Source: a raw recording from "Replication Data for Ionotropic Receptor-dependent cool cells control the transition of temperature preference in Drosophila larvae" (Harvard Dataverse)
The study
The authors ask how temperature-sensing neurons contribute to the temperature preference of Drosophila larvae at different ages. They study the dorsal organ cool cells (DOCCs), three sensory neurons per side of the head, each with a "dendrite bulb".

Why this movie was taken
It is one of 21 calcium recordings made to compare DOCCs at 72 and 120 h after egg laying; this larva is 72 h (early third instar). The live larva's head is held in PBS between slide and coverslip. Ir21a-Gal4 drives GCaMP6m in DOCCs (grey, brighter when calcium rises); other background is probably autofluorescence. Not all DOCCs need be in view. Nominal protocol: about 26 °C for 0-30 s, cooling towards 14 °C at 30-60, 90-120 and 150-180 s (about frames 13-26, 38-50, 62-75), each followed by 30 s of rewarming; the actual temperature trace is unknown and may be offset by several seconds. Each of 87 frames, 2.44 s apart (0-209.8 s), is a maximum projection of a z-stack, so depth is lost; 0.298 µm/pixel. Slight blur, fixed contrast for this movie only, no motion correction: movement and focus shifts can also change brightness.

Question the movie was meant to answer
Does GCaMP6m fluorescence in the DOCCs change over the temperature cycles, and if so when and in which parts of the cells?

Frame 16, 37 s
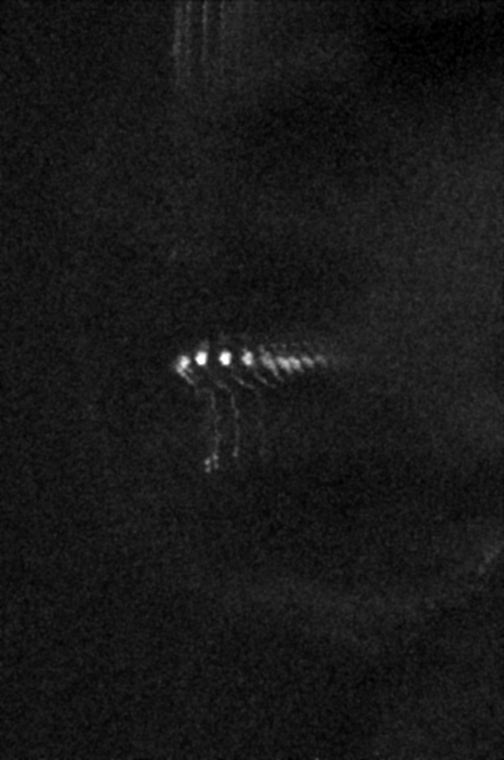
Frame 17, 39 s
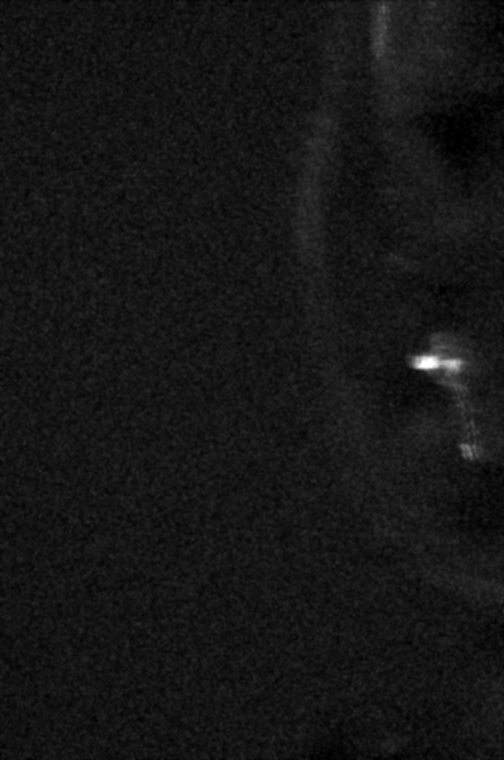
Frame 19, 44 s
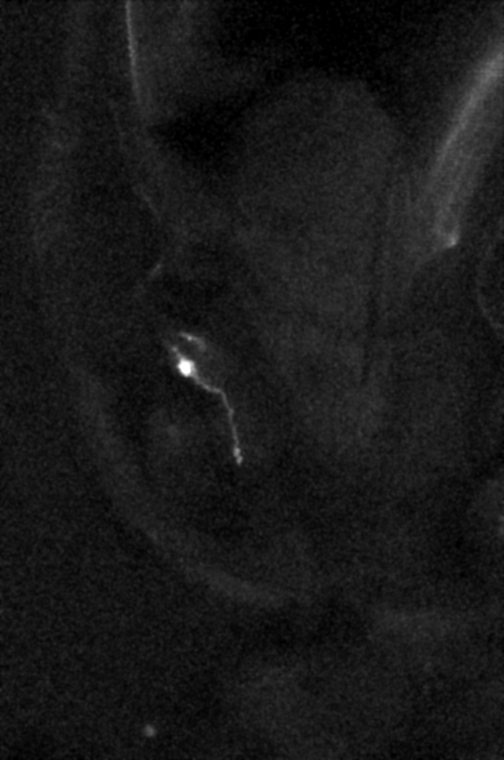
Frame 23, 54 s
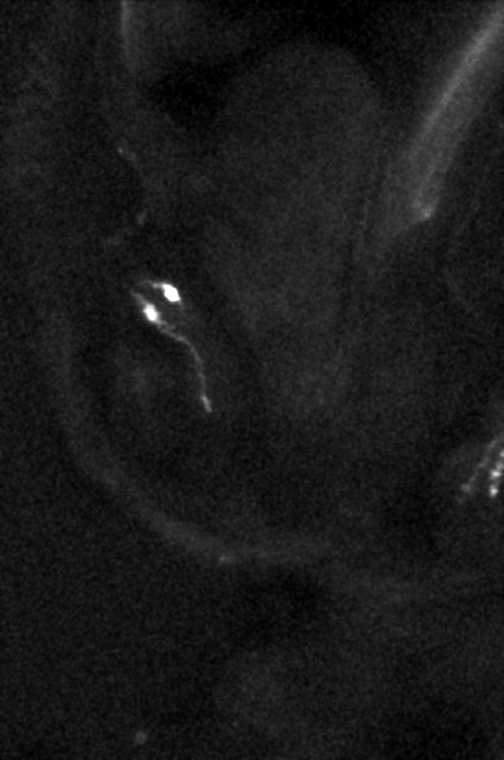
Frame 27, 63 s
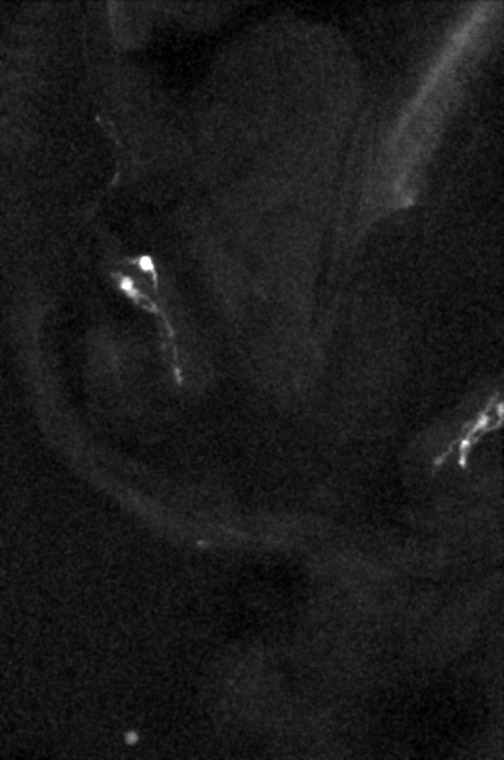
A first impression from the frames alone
Fixed recruitment order: one cool cell follows its neighbour by about 10-12 s in all three coolings. Seen: the soma at the base of the visible dendrite brightens at about 34, 98 and 161-163 s. Its neighbour brightens at about 46-49, 107-110 and 173-176 s. Nearby tissue and mouthparts barely change at the second and third onsets. Known: other work describes two quicker A-type DOCCs and a slower B-type (PMC11459462). Inference: the lag may be a stable difference in threshold or drive, so one organ could signal successive depths of cooling. The follower lies behind its neighbour in the projection, which does not clearly fit the B-type's anterior position, so position and timing disagree.

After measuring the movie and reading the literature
One cool-sensing neuron responds after its neighbour
In one fly larva, one cold-sensing nerve cell lit up about 12-14 seconds after its neighbour in 3 of 3 coolings, which fits an already described slower type of cool cell, although the cell's identity was not tested.

Two things could not be tested: the follower's identity, and the temperature at which it fires. The one identity check available, position, went against the simple answer. What follows separates what is seen from what is inferred.

Seen: in this 72 h larva one dorsal organ cool cell followed its neighbour in 3 of 3 coolings. The leader rose at about 32-34, 96-98 and 160 s; the follower rose at about 46, 108 and 174 s. Half-rise lags were about 13.8, 11.8 and 14.2 s, equal within the 2.44 s sampling. Reference tissue stayed flat, the dim follower was visible while waiting, and its neurite brightened before its soma. Frames at 37-41 s are unusable, so cycles 2 and 3 carry the strongest evidence. Each frame is a maximum projection and both cells saturate. That limits amplitudes, positions and exact half-rise times, but is unlikely to create a repeated lag between cells 9 µm apart.

Seen elsewhere: 4 of 5 other movies show a late cell beside two early ones. One, at 120 h, was tracked: lags about 25, 25.5 and 23 s, with an earlier slow creep in the first cycle. One 72 h larva, by eye, gave about 15, 7 and 5-7 s, so the lag is not always fixed. Two more were scored by eye in one cycle only, one just after motion blur and one with overlapping cells. The fifth shows two synchronous cells and no late one.

Inferred: the follower is the slower B-type cell described in PMC11459462, which reports two quicker A-type cells and one B-type, activating near 32 and 26 C. I put this at about 75%. Against it, the B-type should be most anterior, and 2 of 5 late cells, including this one, lie behind. A second early soma was not resolved here, and naming a cell B-type because it is late is partly circular. Immobilised heads are distorted and cell identity is difficult, which may excuse position but was not tested.

The mechanism is open. A simple temperature threshold predicts last on, first off; the follower fell first in only 1 of 3 rewarmings. Identical nominal ramps cannot separate threshold from delay.

The source paper pools cells and does not discuss order in the passages read. The finding is real in this larva but ordinary. One weak lead remains: the late cell may lag longer at 120 h (15-26 s, two larvae) than at 72 h (5-17 s, three larvae). The ranges overlap and only one of these comparison larvae was tracked, so unprojected stacks with thermocouple records are needed.

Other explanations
1. Two A-type cells with different thresholds or drive: for, position, no resolved second early soma here, inconsistent rewarming order; against, A-types are described as concurrent, and other movies show an early pair plus one late cell. About 17%.
2. Focus, motion or projection artefact: for, movement in cycle 1 and depth lost; against, two cycles with little movement, flat reference tissue, visible waiting soma, neurite before soma. About 3%.
3. Lower indicator level or display scaling hiding an earlier rise: for, resting follower dimmer (about 15 versus 40 in cycle 1) and saturation; against, flat for 4-5 frames in cycles 2 and 3, then a steep rise, with resting levels closer (about 14 versus 22). About 5%.
4. Fixed delay rather than temperature threshold: not separable from the main account, because ramps are nominally identical and the temperature trace is unknown.

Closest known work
Nearest opened: PMC11459462: same laboratory, driver and 72 h stage; two quick A-type cells and one slower, anterior B-type, activating near 32 and 26 C. Same: one later cell among the trio. Left as new: only the per-cycle lag in seconds in this larva, late cells lying behind in two projections, and an untested age lead. It was not read in full. Klein 2015 (PMC4299240) could not be opened and Hernandez-Nunez 2021 was not found, so the primary traces were not compared. PMC10641456 (opened in part): averages all responding cells; identity hard to assign. PMC4851551 (opened in part): pooled traces. PMC9701816 (opened): no match on A/B types.

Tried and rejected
Automated peak picking alone mixed somata with neurites, so leader positions were fixed from checks and the follower sought at a constant offset. Opposite dorsal organ: too few frames near onsets. Precision beyond one frame rejected because of saturation and sampling. Threshold versus fixed delay: rewarming order gave no consistent answer (1 of 3). Cycles 2 and 3 of 6_17_1319 were seen only at low zoom and not scored. Klein 2015 not readable; other searches found nothing relevant.

